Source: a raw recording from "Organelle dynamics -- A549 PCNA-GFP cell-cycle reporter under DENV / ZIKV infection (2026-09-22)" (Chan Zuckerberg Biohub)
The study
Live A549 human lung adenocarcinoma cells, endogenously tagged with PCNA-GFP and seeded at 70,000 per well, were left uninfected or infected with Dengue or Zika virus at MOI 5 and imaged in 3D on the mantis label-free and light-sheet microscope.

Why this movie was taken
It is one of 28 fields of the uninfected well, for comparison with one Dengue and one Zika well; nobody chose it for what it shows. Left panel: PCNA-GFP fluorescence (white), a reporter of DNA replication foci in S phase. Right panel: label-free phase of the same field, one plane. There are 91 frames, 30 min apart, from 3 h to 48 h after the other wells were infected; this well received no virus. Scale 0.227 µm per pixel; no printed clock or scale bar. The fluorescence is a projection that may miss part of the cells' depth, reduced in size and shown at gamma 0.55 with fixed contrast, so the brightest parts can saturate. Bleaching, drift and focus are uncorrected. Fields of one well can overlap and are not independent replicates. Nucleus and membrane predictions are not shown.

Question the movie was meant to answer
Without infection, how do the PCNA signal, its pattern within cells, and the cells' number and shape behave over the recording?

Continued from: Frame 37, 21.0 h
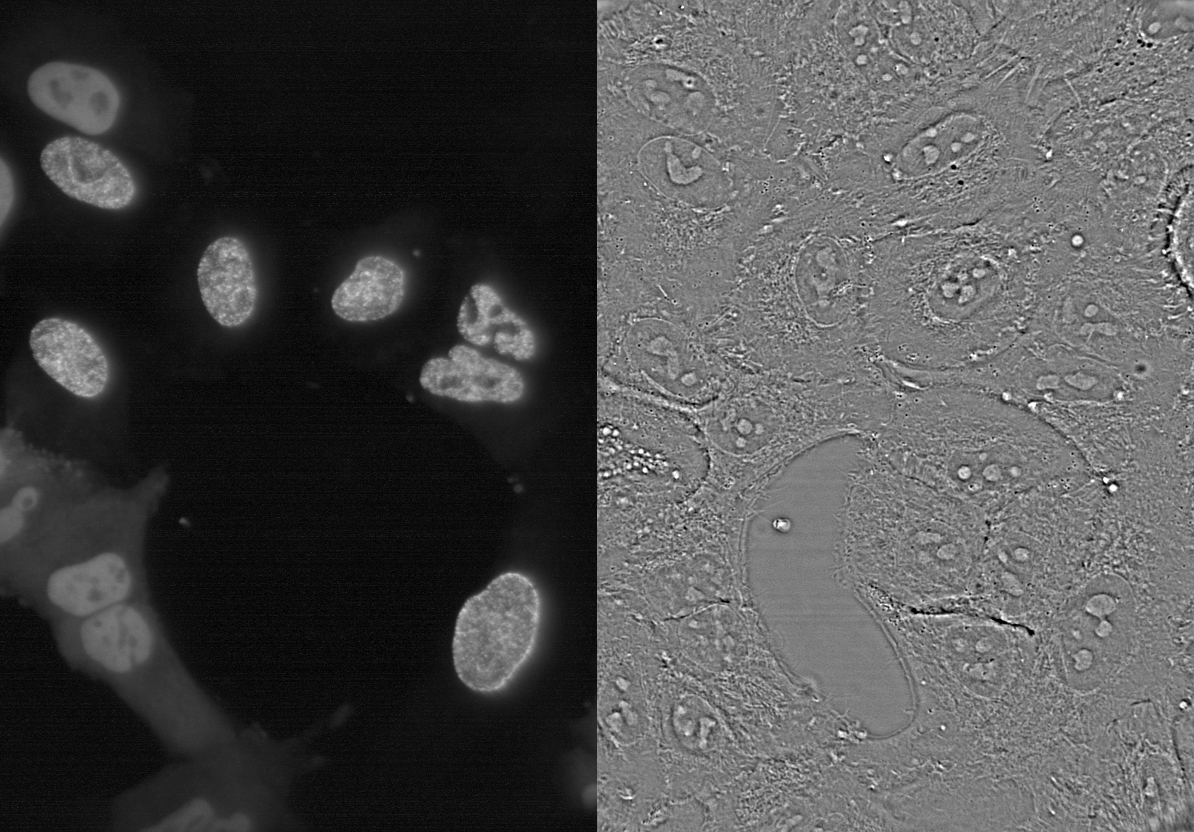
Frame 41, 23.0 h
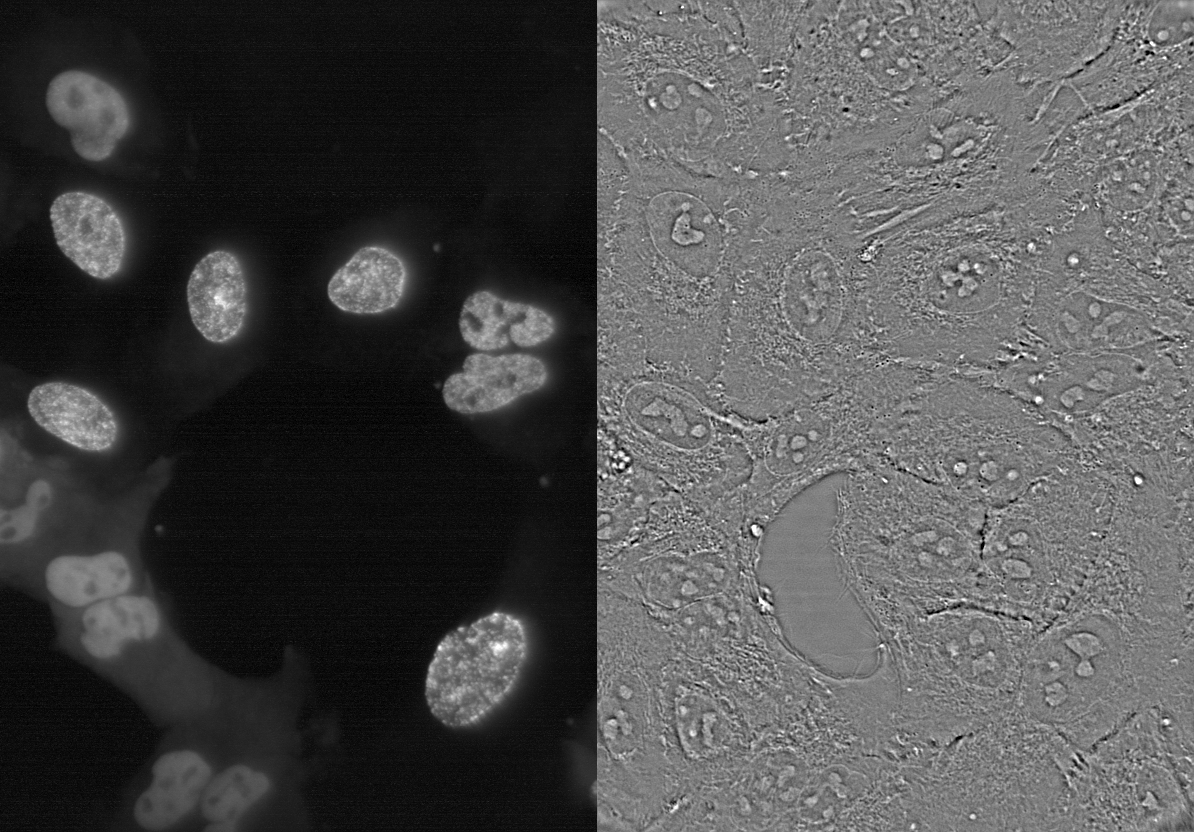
Replication shifts further into late-replicating chromatin. The right-edge nucleus changes most: its fine grain and lined rim break up from 22.0 h into larger, separate foci, with a bright cluster by 23.0 h, placing it in mid-to-late S. One central nucleus gathers PCNA into a bright central patch from 22.0 h, perhaps a heterochromatin block, and the other shows a clearer rim by 23.0 h. All three are still replicating at least 11.5 h after entry, so the heart-shaped cell's long S phase was not exceptional. The notched pair's coarse patches become finer and more even. The topmost nucleus stays smooth but indents abruptly by 23.0 h, probably mechanically.

Two smooth nuclei now sit side by side at the lower edge, supporting division of the cell that rounded at 17.5 h. The rounded PCNA-dim cell at the right reflattens by 22.5–23.0 h, probably after dividing. The granular left-edge cell recedes as neighbours move down beside it. The crescent keeps shrinking, with thin protrusions at its lower end suggesting that crawling contributes.

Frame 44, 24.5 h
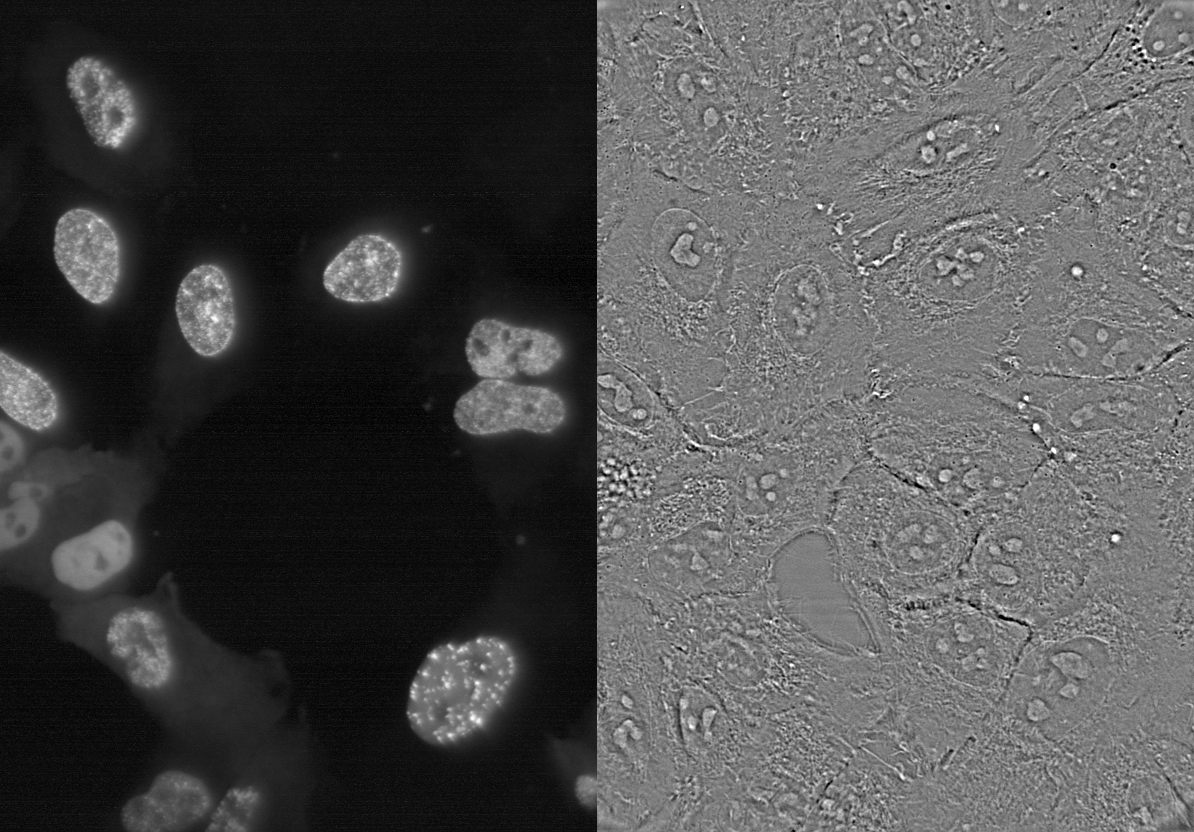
A second wave of cells starts S phase. The topmost nucleus, smooth at 23.0 h, has foci by 23.5 h, clearest in its lower lobe, and is filled with coarse clusters by 24.0 h, so it had been in G1. The lower of two touching nuclei at left, probably the heart-shaped cell's daughters, switches equally abruptly at 23.5 h while its neighbour stays smooth. The lower-edge pair follows, one by 24.0 h and the other by 24.5 h. If these are the cells born around 17.5–18.0 h, G1 lasted only about 6 h, shorter than in the notched pair. They begin replicating with PCNA still in the cytoplasm, so incomplete nuclear recovery does not block S-phase entry.

The right-edge nucleus moves into late S: its PCNA condenses into sharp, separate foci, fewer by 24.5 h, many at the nuclear and nucleolar edges, at least 13 h after entry. The central nuclei develop more distinct foci and rims.

The abnormal left cell's nucleus remains smooth and lobed. Neighbours keep closing the crescent, which has shortened markedly, while bright granules become prominent again at the left edge.

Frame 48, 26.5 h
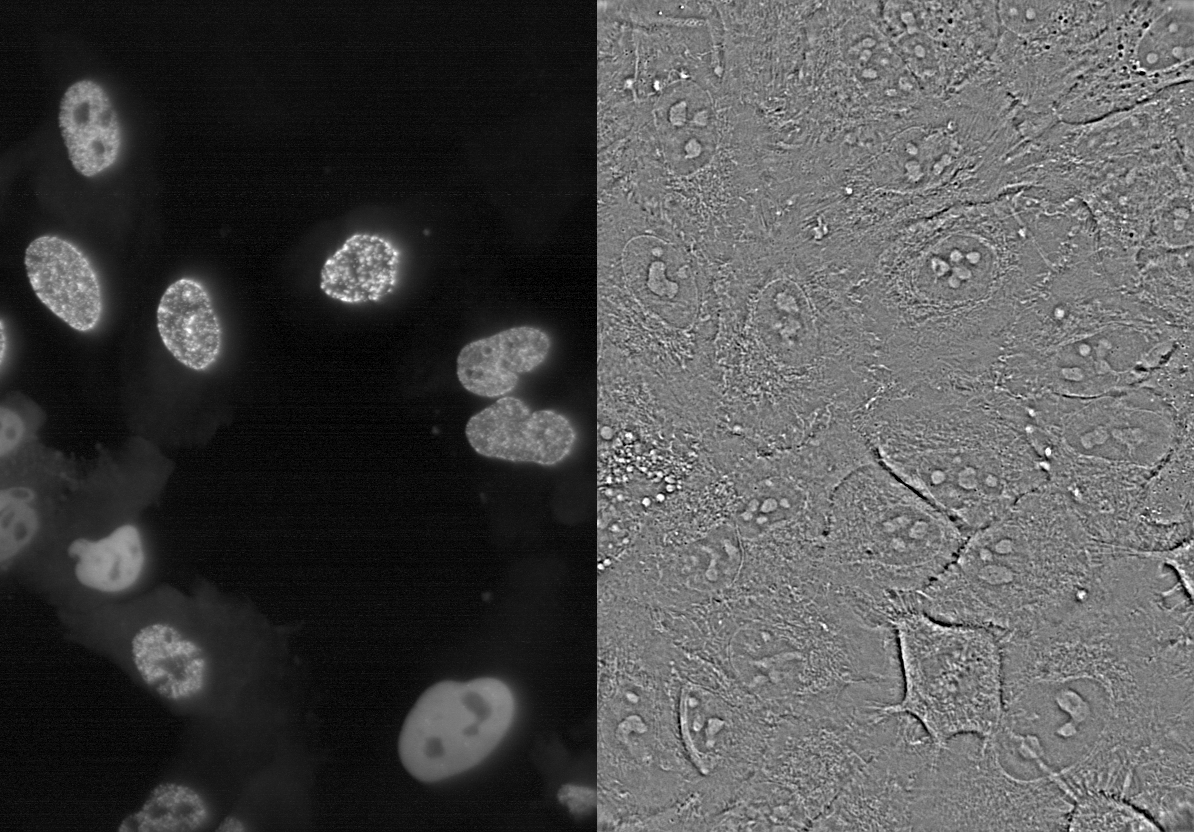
The lower-right nucleus (the "right-edge" nucleus of earlier notes) finishes DNA replication abruptly. Its PCNA is still gathered in many sharp foci at 24.5 h, but is smooth and spares the nucleoli by 25.0 h, so the last clamps were unloaded within half an hour. It remains smooth and is now in G2, after at least 13 h in S. The upper of the two central nuclei follows: its rim and interior foci sharpen until separate bright clusters dominate by 26.5 h, suggesting late S. Its partner coarsens more slowly. The topmost nucleus changes in the opposite way, its first coarse clusters becoming finer and more even as replication probably spreads through early-S chromatin.

Neighbours close the crescent completely between 25.5 and 26.0 h. Just below, a PCNA-dim cell pulls its edges inward by 26.5 h, leaving pointed attachments, and its nucleoli become hard to distinguish. This is probably mitotic rounding, though contraction or stress is possible; cells at the right and lower edges retract too.

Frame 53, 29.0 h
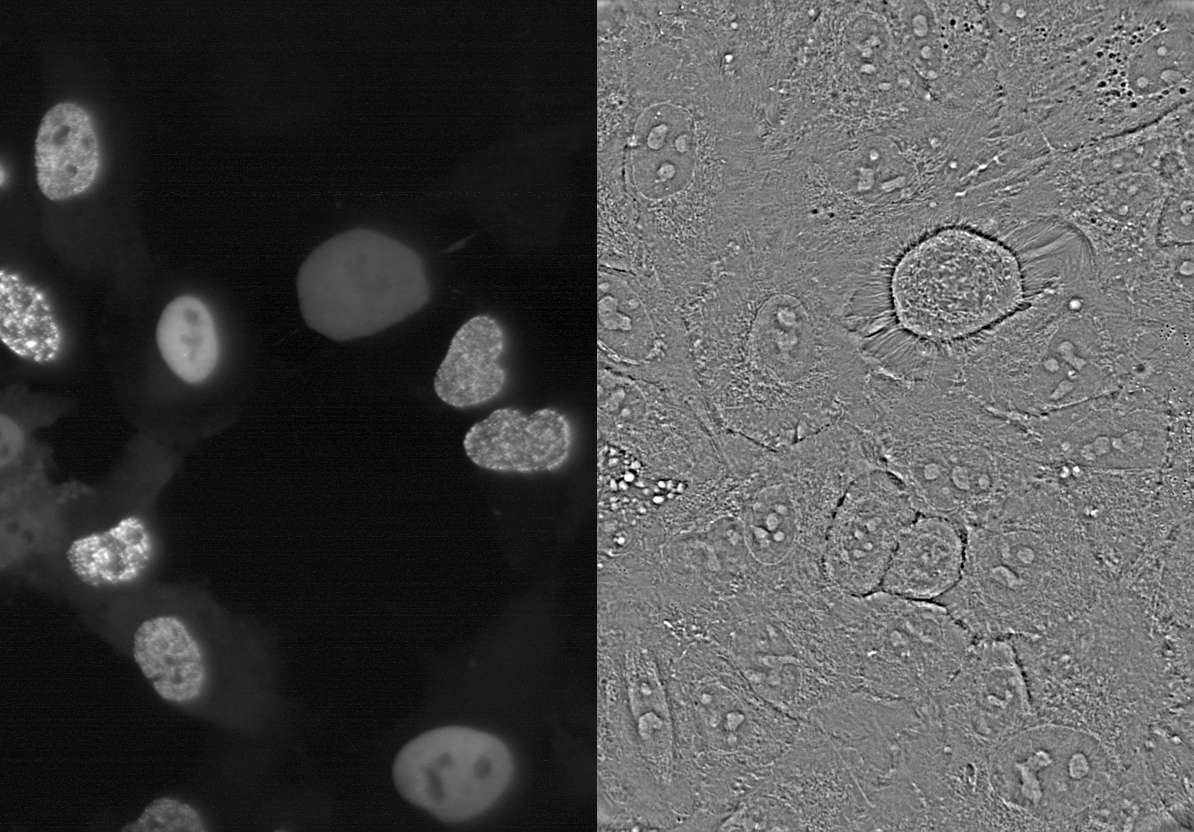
Two cells complete DNA replication, and one goes straight on into mitosis. In the upper central nucleus, PCNA thins to separate clusters by 27.0 h and is essentially smooth by 27.5 h. By 29.0 h the cell is round, ringed by retraction fibres and filled evenly with PCNA, so its envelope has broken down after less than 2 h of G2. Its sister repeats the sequence 1.5 h later: scattered foci at 28.5 h are gone by 29.0 h. They entered S together at 11.5 h, so their S phases lasted about 16 and 17.5 h. The lower-right nucleus is still in G2 after 4 h, so G2 length varies too. The left-central nucleus has moved out of view while still replicating; the elongated top nucleus, now at the left edge, coarsens into late-S clusters.

The lobed left nucleus, the upper of the heart-shaped cell's daughters, abruptly gathers smooth PCNA into coarse, bright foci between 28.5 and 29.0 h. Its G1 lasted about 11.5 h, although its sister entered S at 23.5 h after only about 6 h.

The contracting PCNA-dim cell is replaced by two flattening cells by 27.0–27.5 h, supporting division. A dim neighbour above rounds at 27.5 h and yields two adjoining, respreading cells by 29.0 h.

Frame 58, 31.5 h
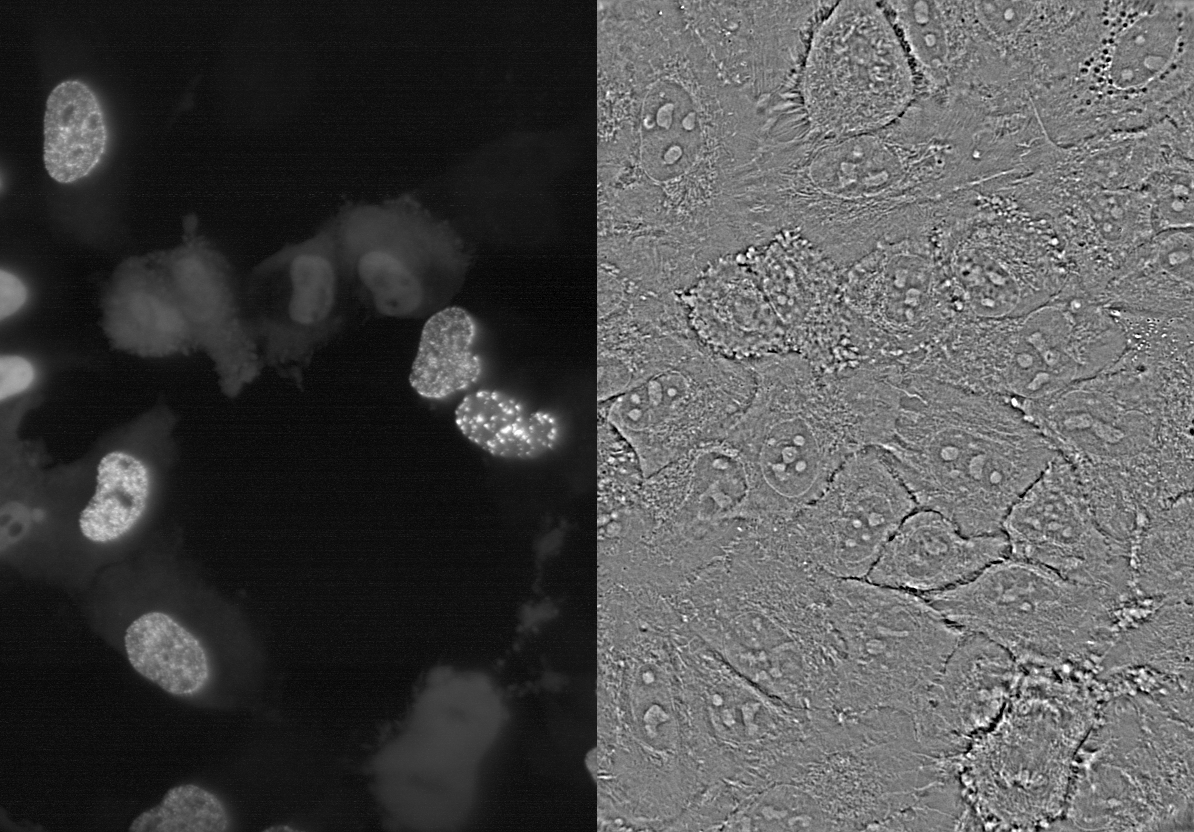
Mitoses cluster as both central cells divide. The upper cell becomes two blebbing daughters by 29.5 h; PCNA is concentrating in their nuclei by 30.0 h and stands out further as they flatten, consistent with continuing import. Its sister rounds at 30.5 h, with a dark bar marking the probable chromosome plate, and splits by 31.0 h. Its last foci vanished about 1.5 h before rounding, another very short G2.

The lower-right cell leaves its longer G2 after about 6 h. Its nucleoli fade at 30.5 h and PCNA fills the cell by 31.0 h, so the envelope has probably broken down. It contracts, blebs and sheds PCNA-containing fragments from a long process; abnormal mitosis or death is possible, and no daughters are resolved.

The elongated top nucleus loses its clusters by 30.5 h, after about 15 h in S, and drifts out at the left edge in G2. A second smooth, bright nucleus enters just below it, clear by 31.5 h, and may be the left-central one returning. The lower notched nucleus condenses its PCNA into sharp late-S foci while its neighbour stays finer, preserving their entry order. The lobed left nucleus fills more evenly. One PCNA-dim cell probably divides; another rounds near the top.

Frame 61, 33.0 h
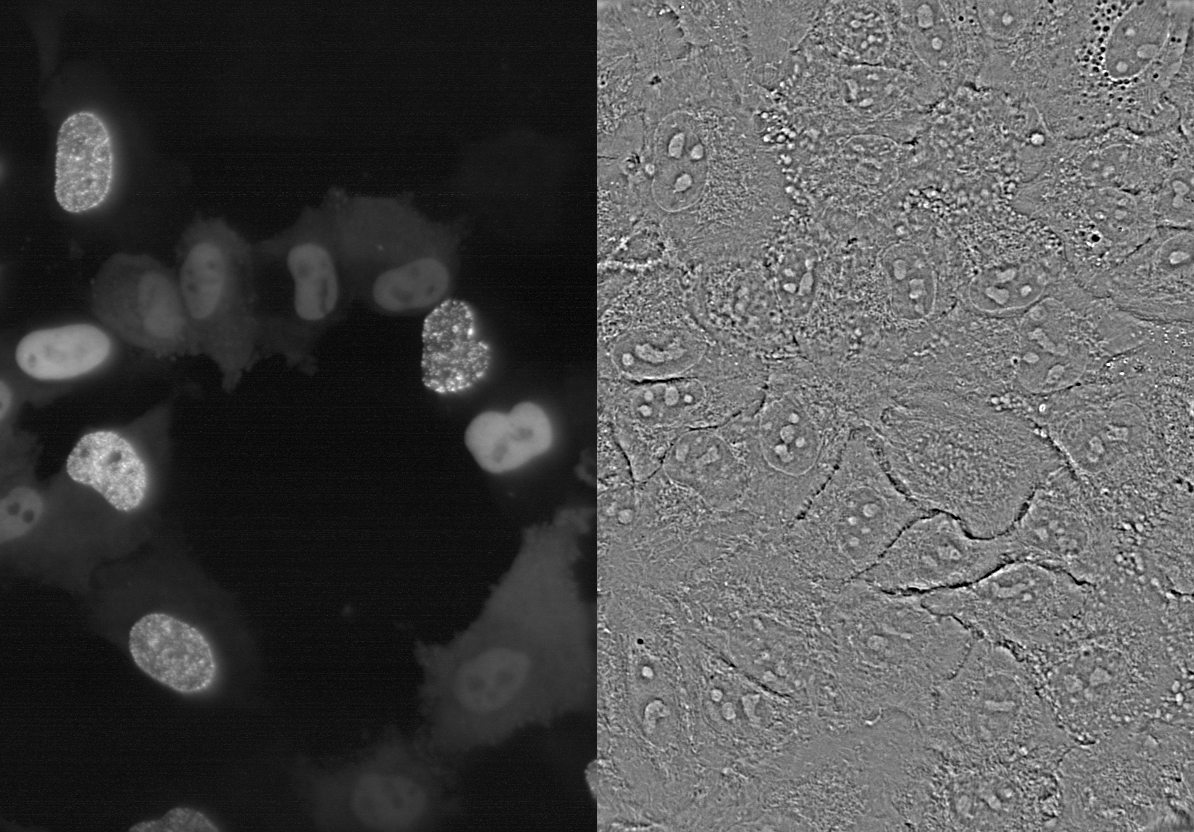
The lower-right cell completes division. The contracted, PCNA-filled mass of 31.5 h has separated into two flattening cells by 32.0 h, each with a PCNA-containing nucleus by 32.5 h. This argues against the death considered earlier and shows that a G2 of about 6 h can still end in division. One daughter spreads along the old process, so its beaded material was at least partly still attached, perhaps guiding respreading.

The lower notched nucleus loses all its sharp foci between 31.5 and 32.0 h and enters G2, after about 15.5 h in S. Its neighbour, which entered later, now condenses its PCNA into separate late-S foci. The topmost nucleus gains a lined rim, consistent with mid S.

The rounded PCNA-dim cell near the top splits by 32.0 h; a neighbour rounds at 32.5 h and reflattens by 33.0 h, probably dividing too. A large dim central cell loses distinct nucleoli by 33.0 h, perhaps in prophase. The central daughters' nuclei sharpen against persistent cytoplasmic PCNA.

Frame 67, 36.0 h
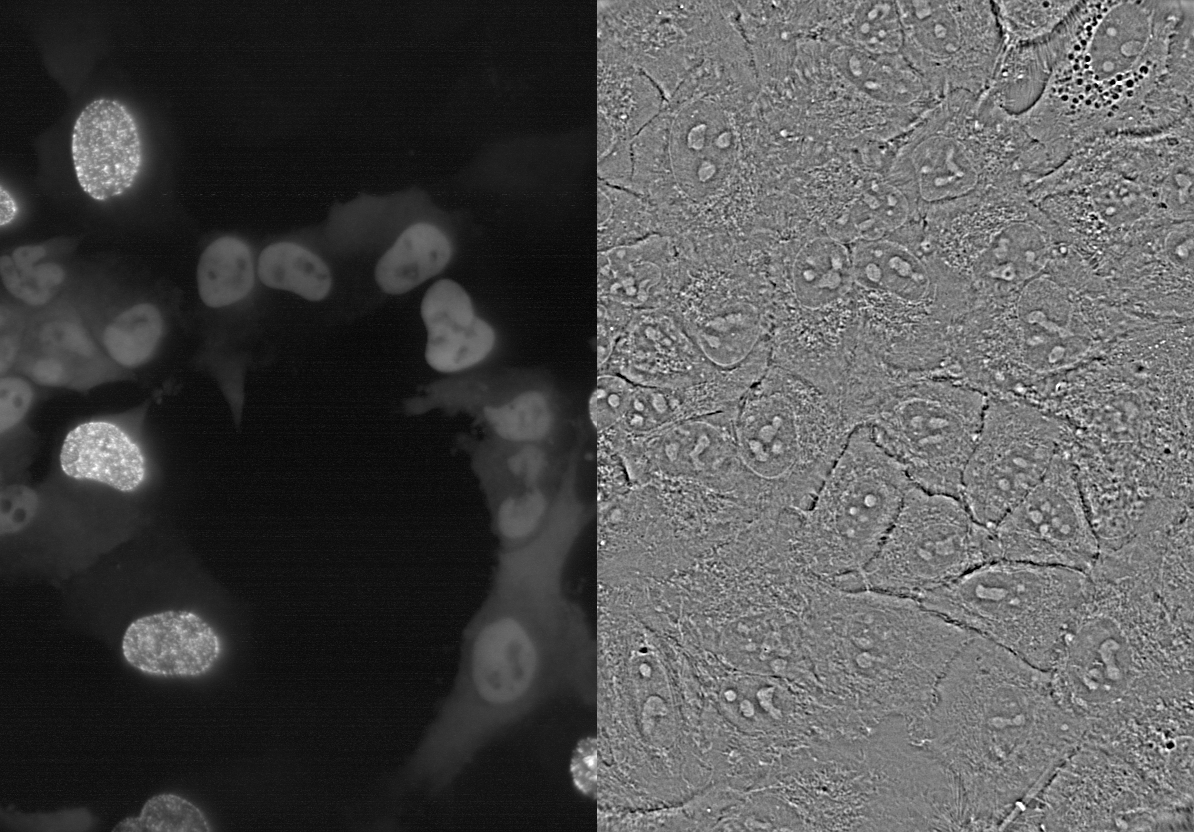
Two G2 cells divide, and the last of the notched pair finishes replication. The smooth left nucleus, which entered the field at 31–31.5 h, indents by 34.0 h. By 34.5 h its cell is round with PCNA throughout, so the envelope has broken down; it was already in G2 on arrival, so its G2 lasted at least about 3 h. The lower notched cell reaches the same state at 34.5 h after only about 2.5 h. It has split by 35.0 h, while the left cell is still cleaving, and both pairs have flattened with PCNA re-entering their nuclei by 36.0 h. The lower notched cell's daughters rebuild irregular nuclei, one of them apparently in two pieces, which suggests faulty chromosome segregation.

The upper notched nucleus thins to few, large foci by 35.0 h and is smooth by 35.5 h. Its S phase lasted about 16.5 h, close to its sister's 15.5 h, so the later entry largely explains its later finish. The topmost nucleus keeps a lined rim and distinct interior foci, still in S after about 12.5 h.

The dim central cell was indeed in prophase: at 33.5 h it is round with a central chromosome band, and two flat daughters replace it by 34.0 h. The earlier central daughters' nuclei brighten relative to their cytoplasm, consistent with continued import. A cell at the upper-right edge retracts, possibly for mitosis.

